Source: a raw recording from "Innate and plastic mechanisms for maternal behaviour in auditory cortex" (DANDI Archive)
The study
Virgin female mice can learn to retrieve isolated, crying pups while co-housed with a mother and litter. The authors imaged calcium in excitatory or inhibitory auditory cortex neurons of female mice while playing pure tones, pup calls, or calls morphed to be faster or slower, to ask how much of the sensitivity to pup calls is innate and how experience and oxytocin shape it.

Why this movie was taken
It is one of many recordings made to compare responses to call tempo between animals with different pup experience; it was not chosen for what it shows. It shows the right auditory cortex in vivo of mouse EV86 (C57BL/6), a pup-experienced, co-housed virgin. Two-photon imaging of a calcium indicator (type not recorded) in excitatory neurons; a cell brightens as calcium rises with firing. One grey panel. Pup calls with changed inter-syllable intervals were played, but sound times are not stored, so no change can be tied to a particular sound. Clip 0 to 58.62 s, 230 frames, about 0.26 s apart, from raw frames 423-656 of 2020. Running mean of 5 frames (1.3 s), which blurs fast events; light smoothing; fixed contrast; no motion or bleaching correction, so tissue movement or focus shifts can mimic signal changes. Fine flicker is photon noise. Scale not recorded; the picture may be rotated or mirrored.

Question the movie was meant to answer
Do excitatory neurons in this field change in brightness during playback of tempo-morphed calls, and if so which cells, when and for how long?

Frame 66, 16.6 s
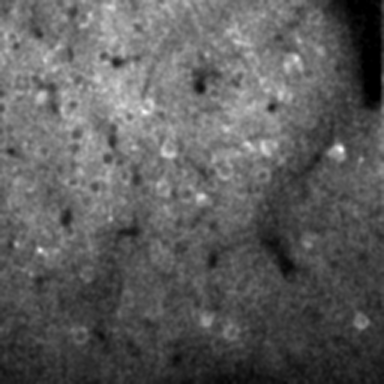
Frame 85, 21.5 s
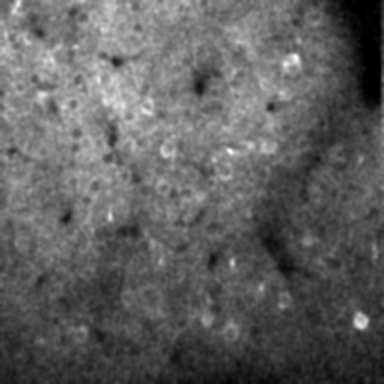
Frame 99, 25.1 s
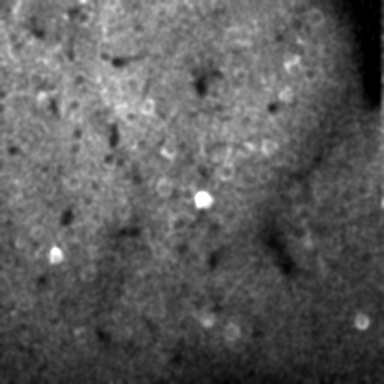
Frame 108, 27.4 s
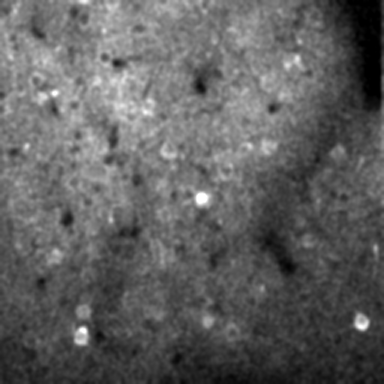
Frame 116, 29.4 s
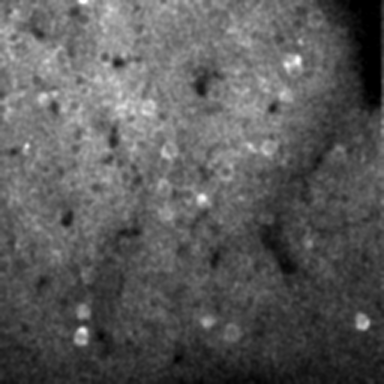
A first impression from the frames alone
Shared population events may sit on a lattice of about 5 s, with one clear off-beat event. Streaks and neuropil brighten near 21.6, 26.6, 41.7, 46.7, 51.7 and 56.5 s, and the far lower and lower-left neurons join most of these. Successive gaps of about 5 s, plus one of about 15 s, fit a 5 s grid. In that long gap, other cells are active near two grid times (small mid-field cell and left-edge spot near 31.2 and 36.5 s), while the strong event at 33.3-34 s falls off the grid. Inference: a fixed-interval sound could engage one group on most trials and other cells on the rest. A slow internal or arousal rhythm, or rhythmic depth movement, could give the same pattern. The notes described intervals of five to seven seconds and did not test a lattice.

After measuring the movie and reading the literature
Shared bursts are real; five-second beat is unproven
Two nerve cells and two fine processes in a mouse's auditory cortex often light up together, in eight main bursts over forty seconds, but the apparent five-second beat weakens when the times are measured, has several off-beat bursts, and does not show convincingly in any of five other recordings.

The decisive tests, alignment to sound times and the full 2020 frames, could not be run. What follows rests on 8 or 9 events in one clip.

Seen: a far-lower neuron, a lower-left neuron and two thin processes brighten together. Mean pairwise derivative correlation is 0.61, against a shuffle limit of 0.14, and their rises mostly exceed the local background. The ROIs were chosen because they looked synchronous. Eight main onsets run from 16.1 to 55.6 s, with a weak ninth at 43.8 s. Membership is partial: 7, 5, 5 and 6 of 8 events for the four, and 2 of 8 for three other streaks; neither named cell joins near 41 s. Neuropil follows by correlation, although it passes its own threshold at no event. Lateral shift is small, and vessels and a focus proxy do not change consistently. Sharpness does follow neuropil (0.71), so depth movement is unlikely rather than excluded.

The 5-second lattice is weaker than reported. The reader's six times match contact-sheet frames whose three-step spacing is 5.02 s. Measured gaps are 4.35 to 7.94 s. Seven of eight main onsets, or seven of nine with the weak one, lie within 0.45 s of a 5.0 s grid, and two other cells are active near two empty grid times. With the period searched, p is 0.042 or 0.36 depending on the null's minimum gap, 0.26 or more with nine events, and 0.16 for thirteen field-wide bursts. Narrow searches reach 0.009 and a fixed 5.0 s reaches 0.003, so the lattice is not refuted. The 33 s event is not alone: bursts near 24.3 and 49.4 s also miss the grid. A simulated complete lattice gives R near 0.98 and irregular events reach the measured 0.73 in 4% of runs; the data lie between.

The lattice repeats convincingly in 0 of 5 other movies; one from the same mouse is nominally positive in two tests. An injected control was recovered in only 3 of 6 movies, so these nulls are weak. The running mean and the short excerpt could both help make a chance near-lattice.

Cause is untested. Irregular shared events are my first choice (about 0.55). A playback schedule near 5 s stays at about 0.33: four recording lengths are multiples of 5.12 s, but 5.12 s fits worse than 4.94 s. The source paper could not be opened. The nearest opened work, PMC12685297, already reports differing auditory ensembles on repeats of a sound, so even the sound-driven reading would add little.

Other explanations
(1) Call playback near 5 s, with failures, different cells on some trials, and extra spontaneous events. Required test (alignment to sound times) cannot be run. For: 7 of 8 main onsets near the grid; other cells at two empty grid times; all four recording lengths given (820, 980, 1220, 2020) are multiples of 20 raw frames, 5.12 s. Against: best period is 4.94 s and 5.12 s fits worse; strong bursts at 24.3, 33.0, 49.4 s; no phase at 20 frames in the main movie (p=0.70). About 0.33. 
(2) True internal or movement rhythm. For: movement-related activity exists in auditory cortex. Against: no behaviour stored and no reliable rhythm. About 0.08. 
(3) Rhythmic depth movement. For: sharpness follows neuropil (0.71) and some stable cells rise a little. Against: cell-selective rises above their annulus, no consistent vessel change, unchanged template proxy. About 0.04. 
(4) Contact-sheet time steps (3 steps = 5.02 s) made the reader's list too clean; about 3% of simulated irregular series would do so by sampling alone, so this is a contribution, not a full explanation.

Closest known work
Nearest opened: PMC12685297 (passages): repeats of one sound in auditory cortex activate differing sparse ensembles. Same idea as 'other cells on the other trials'; differs in having known sound times and no lattice. PMC5519560 (passages): neuropil modulation in visual cortex is coherent over at least 200 micrometres and state-dependent; same kind of shared signal, different area. PMC13326863 (passages): 6.3% of auditory cortex neurons modulated by spontaneous whisking; bears on the state rival. PMC6737089: abstract only. PMC8387235 and PMC13321355: opened by keyword, nothing on this. PMC7677212: not available. Nothing shown here is left as new; only an unproven lattice would be.

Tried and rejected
Per-pixel onset detector: too few onsets and penalises frequent firers; it gave p=0.87 for 4.8-5.3 s in the main movie. Pooled-noise detector: p=0.57, 0.25 and 0.71 near 5 s in the main movie at three thresholds, but its injected control also failed there (p=0.094). Autocorrelation: far-lower 0.20 (p=0.035) and streak composite 0.28 (p=0.017) near 5 s; streak 1, streak 2 and both neuropil traces not significant (p=0.12-0.35); simulated power about 0.5. Per-ROI event times: best p=0.058 at 5.12 s for far-lower, others 0.10-0.23. Neuropil peaks fit no period in any of six movies, nor a clear 2.5 s sub-rhythm. Adding 17.9, 24.35, 28 and 49.2 s to a reader-style list moves p from 0.002 to 0.20. 
PROCESSING: the 5-frame running mean blurs by 1.3 s and hinders separating close events, so it can make gaps look more even; a simulated detector has median onset error 0.45 s. The short excerpt (230 of 2020 frames) leaves only 8-9 events and could produce a chance near-lattice. There is no projection of planes.

